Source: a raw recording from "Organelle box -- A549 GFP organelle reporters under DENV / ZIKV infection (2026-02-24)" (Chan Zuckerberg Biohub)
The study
Live A549 human lung adenocarcinoma cells, each well carrying one GFP-tagged organelle marker, were imaged in 3D every 6 h on a spinning-disk confocal, with dengue virus, with Zika virus, or uninfected (two replicate wells).

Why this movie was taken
It is one of 8 dengue-well fields (C1) with the MAP4 marker, part of a systematic collection and not chosen for any event. Left: GFP-tagged MAP4, a microtubule marker, as a maximum projection that may not span the cells' whole depth. Right: label-free phase of the same field, one plane. Scale 0.352 µm per pixel. There are only 4 frames, at 0, 6, 12 and 18 h after the first; filming began a few hours after virus was added, exact delay and dose not given. Contrast is fixed, with gamma 0.7, and the brightest parts can saturate; bleaching, drift and focus are uncorrected. No channel reports which cells are infected, and cells can move, divide or detach unseen between frames. Fields of one well may overlap and are not independent replicates; comparison fields come from Zika (D1) and uninfected (A1, B1) wells.

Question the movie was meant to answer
What, if anything, changes in the MAP4-GFP pattern and in the cells' number, shape and phase appearance over 18 h in a dengue-exposed well, and does it differ from uninfected wells?

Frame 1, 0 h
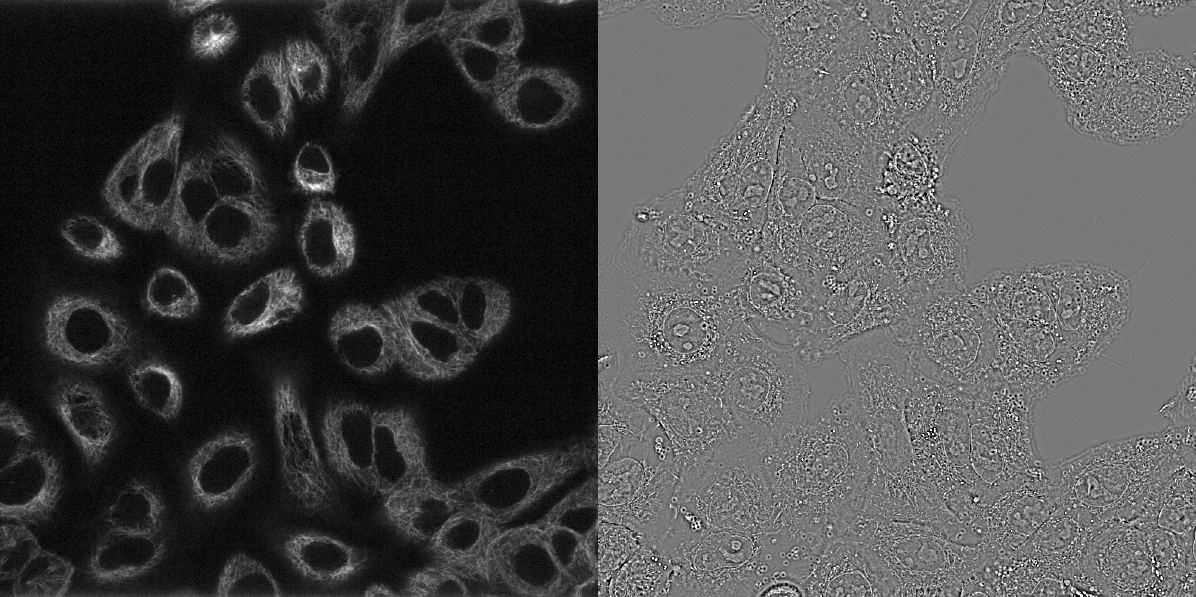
A549 cells are epithelial lung carcinoma cells that spread as cohesive islands, and their microtubules position the nucleus and organelles and carry vesicles by dynein and kinesin. MAP4 binds along the microtubule lattice and stabilises it, so MAP4-GFP reports the array, though brightness also depends on how much each cell expresses. Dengue replicates on ER-derived membranes, often perinuclear, and in other cells its envelope protein is moved inward along microtubules by dynein (PMC3186794). The movie asks whether the array, cell shape or survival changes as infection proceeds.

At this point most cells look like a healthy interphase population. Fine MAP4 filaments weave around dark nuclei that exclude the protein, and several cells hold a denser mass on one side of the nucleus, probably the centrosome–Golgi side. Some cells are probably dividing: one, cut by the field's edge, is a smooth refractile dome in phase, and in one corner two compact neighbours carry radial MAP4 fans under a cortical rim, as daughters do while rebuilding their arrays. Other paired nuclear voids could be binucleate cells or close neighbours. In phase, flat cells with nucleoli and granular cytoplasm extend well beyond the MAP4 signal, so their thin margins probably lie outside the projected depth rather than lacking microtubules. The sheet leaves about a fifth of the field open. One compact, granule-rich cell beside that space has dense MAP4 below a clear nuclear void, arguing against mitosis; it may be stressed or weakly attached. A few hours after virus addition, nothing here identifies infected cells, and this is not an uninfected baseline.

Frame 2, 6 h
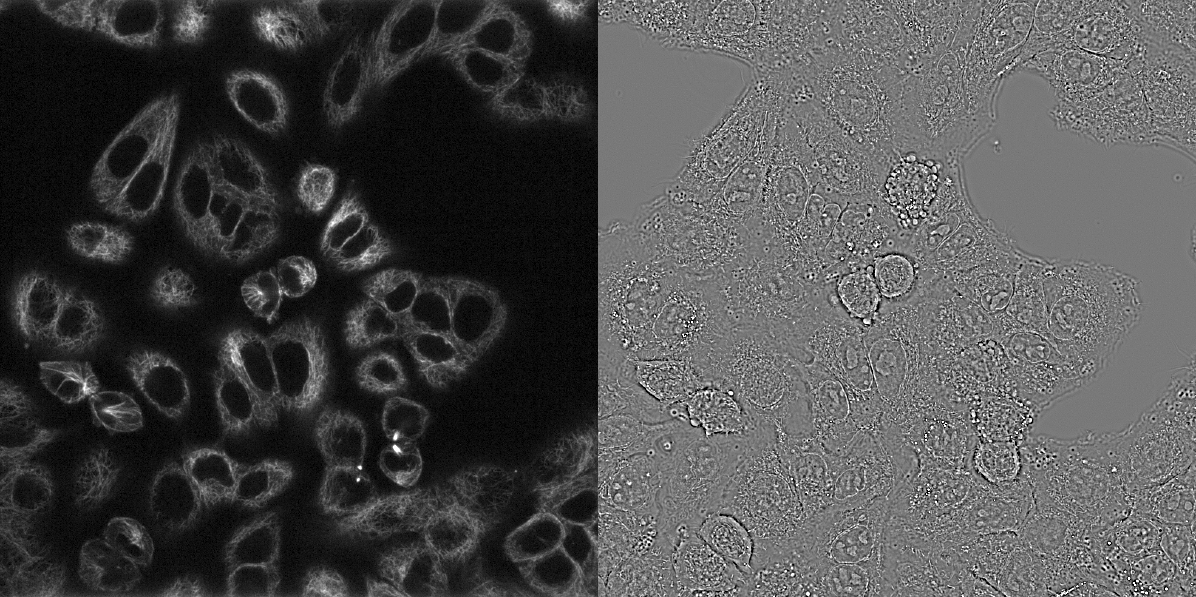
The population is still cycling six hours on: about five A549 pairs are now late in division, where only one likely pair and one rounded cell were seen at 0 h. In the clearest, two rounded daughters are joined by a pair of intense MAP4 bars flanking a dark gap, the signature of a midbody, where bundled antiparallel microtubules bridge the cells while the gap is probably packed protein that excludes the label. A flatter neighbouring pair has only two small dots, probably a thinner, later bridge. Other paired cells, compact in phase, carry radial or fan-like bundles, consistent with daughters rebuilding interphase arrays. No obvious metaphase spindle appears, perhaps because metaphase is brief whereas midbodies can persist for hours.

The sheet has also spread into parts of the open space, which falls from about 22% to 15% of the field. Most other cells keep a fine filament network, so no general microtubule collapse is visible. One nucleus is bent into a horseshoe around a dense MAP4 pocket, probably the centrosome–Golgi region. The granule-rich cell remains rounded, its nuclear void now indistinct; that duration favours stress or detachment over normal mitosis, but does not implicate dengue.

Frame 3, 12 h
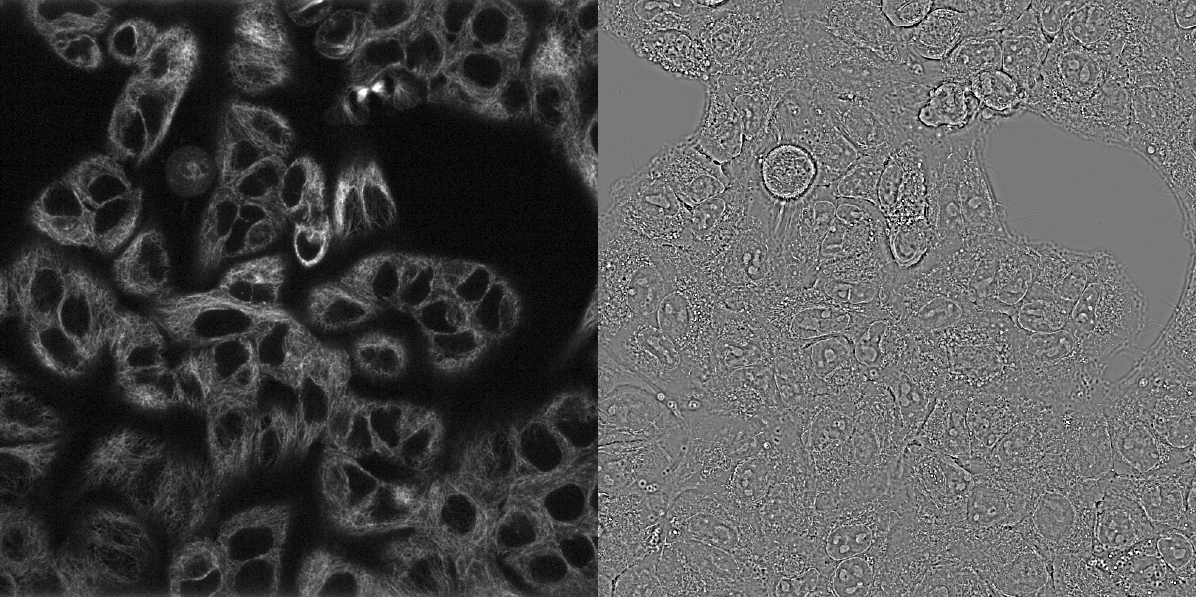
The cells are still moving through division and back into interphase, so no block to mitosis or cytokinesis is evident. One newly rounded cell, about 18 µm across, has diffuse, dim MAP4 around a small central fibrous structure, probably a spindle; in other cells, mitotic phosphorylation weakens MAP4's grip on microtubules, which would explain the haze. Thin retraction fibres at its base support mitotic rounding. At the edge of the open space, another compact pair is joined by a bright, gapped midbody, and a second compact pair nearby has MAP4 drawn into curved bands, probably daughters a little further on. The particular bridges and rounded daughters of 6 h have gone, presumably through abscission and respreading.

Cells have filled more of the open space, now about 8% of the field, and many more nuclei are outlined by MAP4, so proliferation or arriving cells must add to spreading. Dense interphase networks persist. One elongated cell carries long parallel bundles, which fit stretching as well as any infection effect. Near the former granule-rich cell now lie an elongated granular cell and a compact one with a MAP4 rim. It may have respread or divided, weakening my detachment reading, though identity is uncertain.

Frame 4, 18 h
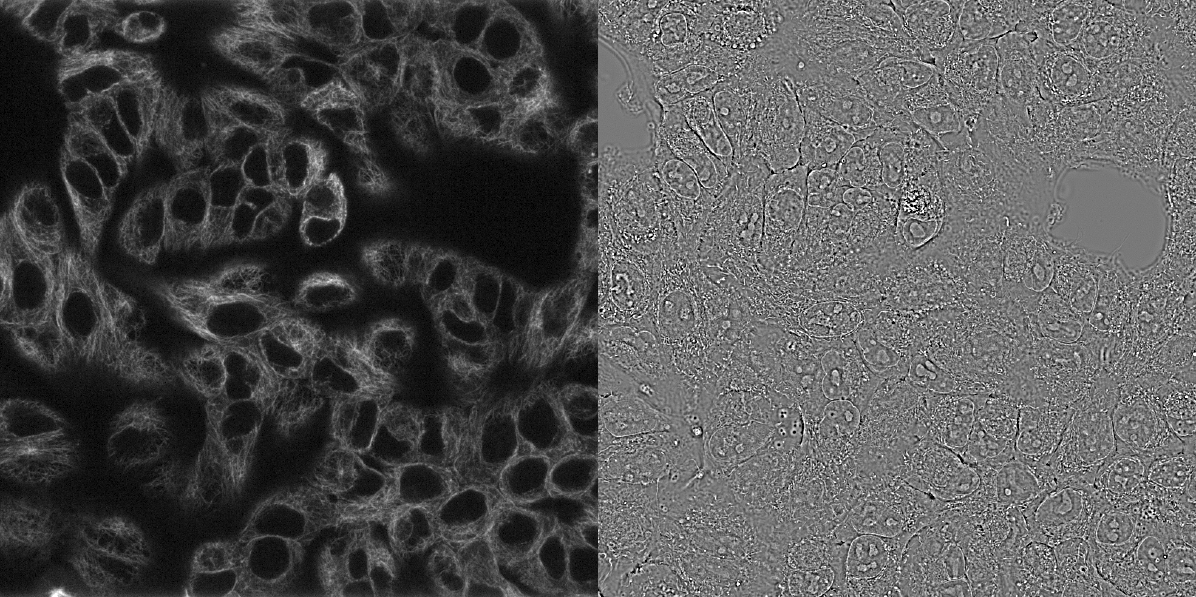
The cells have nearly sealed the open space: a bay of about 2,500 µm² at 12 h is now a hole of about 800 µm² in phase, and only 2–3% of the field is bare. Thin, smooth sheets of cytoplasm surround the hole, while MAP4 filaments end farther back. Lamellae are probably advancing, with their microtubules too thin or too low to register. Nuclei are also packed more closely than before, so spreading is not the whole story; division, and perhaps cells moving in from outside, must contribute.

The rounded cell and gapped midbody of 12 h are gone, presumably having finished mitosis and abscission. Division has not clearly stopped, because an intense, saturating MAP4 mass is cut by the field's edge, and earlier signals that bright were mostly midbodies; it may be another midbody or a spindle. Four snapshots cannot show whether division is slowing with crowding or infection.

MAP4 still forms dense interphase networks. One crescent nucleus cups a filament-lined pocket. Other work reports microtubule cages around Zika replication sites within about 20 h, while the cage described for dengue is vimentin (PMC11891074); similar pockets at 6 and 12 h and the centrosome–Golgi region make a viral cause only a guess. A compact granule-rich cell is still attached beside a clear nucleus, perhaps the earlier one or its daughter, so detachment looks unlikely.

No general dengue effect is visible, though an infected minority could be hidden; only the uninfected wells can test subtler differences.

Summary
A549 cells use their microtubules as an interphase scaffold and rebuild them for division; MAP4-GFP follows both states. At 0 h, a cohesive sheet with wide bays, bare over about 22% of the field, had fine MAP4 networks around label-excluding nuclei; one edge cell was probably rounded for mitosis and one pair looked newly divided. By 6 h about five pairs were late in division. One was joined by bright MAP4 bars flanking a dark midbody gap, and others had fan-like arrays, probably daughters restoring interphase networks. By 12 h those figures had gone, presumably through abscission and respreading, while a newly rounded cell, probably in mitosis, showed hazy MAP4 around a small fibrous centre, another pair was joined by a gapped midbody, and a further compact pair had banded arrays. By 18 h these too had gone, leaving one intense MAP4 mass cut by the field's edge, possibly a midbody or spindle, and a crowded sheet with only 2–3% of the field bare. Thin lamellae led the closure, with detectable MAP4 filaments lagging behind. Visible nuclei roughly doubled while covered area grew only about a quarter, so added cells, by division or arrival, mattered as well as spreading. A granule-rich cell was compact at 0 and 6 h; at 12 h the granules lay in an elongated cell, and whether the compact one at 18 h is the same is uncertain.

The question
The movie answers this partly. Across 0 to 18 h, MAP4 shows no general collapse, bundling or loss, and its mean brightness within labelled areas is steady. Division figures recur, and the later frames show a denser sheet, more closely packed cells, a few elongated bundled cells and some indented nuclei. Phase shows no widespread rounding, lysis or detachment. Four uninfected fields from two wells look alike in these respects: their bare area also shrinks over 18 h (for example from 31% to 6%), their MAP4 networks persist, and they too contain midbodies, hazy mitotic cells and indented nuclei. So nothing obvious here is specific to dengue, and crowding and normal cycling can explain the changes. Subtle differences remain untested, because fields of one well are not independent. Infected cells are unmarked, so a small affected fraction, or an effect appearing after 18 h, could be missed.

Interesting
Late divisions cluster at 6 h in this field. This could be a partly synchronised wave after handling or medium change, or chance. By eye, the four uninfected fields do not peak at 6 h and mostly show more mitotic figures at 12 or 18 h, which argues against a wave shared by all wells. My confidence in a real wave is low. Counting mitoses in every field, with shorter intervals, would test it.

Indented nuclei beside MAP4-rich pockets are present from 6 h. They could reflect viral replication sites pressing on nuclei, centrosome–Golgi crowding, or lobed nuclei common in this cancer line. Similar nuclei in uninfected wells show that infection is not needed, though it could still add some. Staining for double-stranded RNA or viral NS3, with centrosome, Golgi and DNA markers, would separate these.

At 18 h lamellae extend beyond detectable MAP4. Actin-driven protrusion may lead the microtubules, or peripheral microtubules may carry little MAP4 or lie outside the projection. Flat margins already lay beyond the label at 0 h, and in uninfected fields, so the mismatch is general. I am confident of it, less so of its meaning. Tubulin and actin staining through the full depth would decide, and blocking proliferation would show how much closure spreading alone achieves.

